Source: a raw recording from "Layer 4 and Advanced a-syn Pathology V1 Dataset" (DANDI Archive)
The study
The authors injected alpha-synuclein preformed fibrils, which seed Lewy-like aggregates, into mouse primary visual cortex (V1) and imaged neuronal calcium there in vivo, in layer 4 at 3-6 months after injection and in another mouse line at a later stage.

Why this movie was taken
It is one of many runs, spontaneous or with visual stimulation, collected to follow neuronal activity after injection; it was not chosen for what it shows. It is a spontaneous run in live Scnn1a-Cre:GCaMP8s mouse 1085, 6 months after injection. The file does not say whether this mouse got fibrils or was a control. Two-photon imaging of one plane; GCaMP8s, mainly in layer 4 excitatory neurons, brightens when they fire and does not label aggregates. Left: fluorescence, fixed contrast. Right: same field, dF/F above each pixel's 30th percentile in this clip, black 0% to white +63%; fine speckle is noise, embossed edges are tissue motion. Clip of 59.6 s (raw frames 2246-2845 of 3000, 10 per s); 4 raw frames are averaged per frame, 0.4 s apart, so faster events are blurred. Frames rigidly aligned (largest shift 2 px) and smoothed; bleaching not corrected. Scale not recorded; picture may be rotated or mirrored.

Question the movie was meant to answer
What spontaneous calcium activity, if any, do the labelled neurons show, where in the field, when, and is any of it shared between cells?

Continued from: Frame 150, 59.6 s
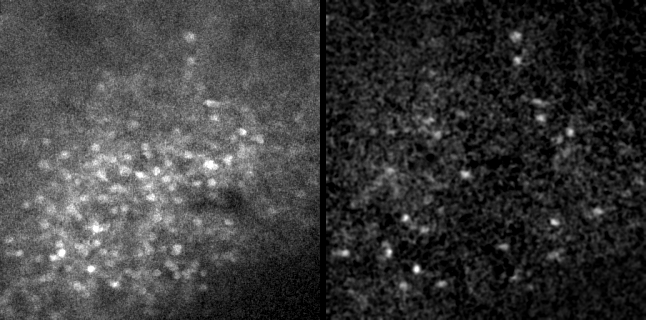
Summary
Layer 4 excitatory neurons receive thalamic and local cortical input and can fire without a stimulus; GCaMP8s reports that firing through calcium entry. Throughout the minute this network stayed sparsely active: usually about a dozen cells stood out among more than a hundred visible somata, and most of the active set changed every few seconds. A near-lull at 16.8–18.0 s, with about five active cells, gave way to a loosely shared episode. Its deeper cluster lasted about 2 s, but four widely spaced lower neurons stayed elevated together until about 25 s or later. Further overlaps came at about 29–32 s, when the tissue also moved, and 39–41 s. One lower-edge neuron became strong at 36.0 s, peaked near 41 s, fell to about half from 51.6 s, reached a low at 55.6 s and strengthened again by 57.6 s, never returning to its resting level. Activity was somewhat busier in the last 10 s. The pattern suggests changing, partly shared input acting on cells with different firing durations, but the movie does not show connections.

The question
Partly answered. Labelled neurons clearly show spontaneous calcium activity, from brief bursts to signals lasting many seconds, scattered through the patch, its edges and outlying sites from 0.0 to 59.6 s. The best evidence comes from cells that stay bright when diffuse dF/F is low, as at 20.8, 36.0 and 50.4 s. Some activity is shared: more pairs of cells rise and fall together over several seconds than when their traces are shifted in time at random, but near pairs are no more alike than far ones. The largest number active at once, about 23, is within what such shifts produce, so no population-wide synchronous event is established. A small lasting change in the image between about 30 and 37 s, when the tissue also moved, could add to slow correlations. Order within 0.4 s, the drive and any link to fibrils remain unresolved.

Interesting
First, the lower-edge neuron stayed above its resting level for over 23 s, 15 of them near its peak, while its neighbours came and went. It could receive persistent input, be unusually excitable or clear calcium slowly; its renewed rise at 57 s favours continued spiking over slow clearance alone. Targeted electrical recording with imaging would separate these, and the full run would show whether it recurs.

Second, close neighbours often diverged, as in the pair above the patch at about 52–53.6 s and two lower-patch cells at 59.2–59.6 s, whereas the four lower neurons active from 18.4 s were far apart. Shared input may therefore reach distributed subsets more than local clumps. I am moderately confident; a longer recording with neuropil subtraction would test it.

Third, diffuse dF/F repeatedly rose and collapsed across the field, by up to a tenth of total light within 0.4 s. Most of these swings scaled the picture without moving or rearranging the cells, so I no longer need brain movement to explain them; movement is evident at some moments, such as 30.8–32.0, 37.2 and 55.6 s. Arousal-linked neuropil activity or fluctuating illumination are open, while blood volume seems slow for the abrupt steps. Two other mice of the dataset show similar jumps. A calcium-insensitive red reference, with pupil and running records, could distinguish them.

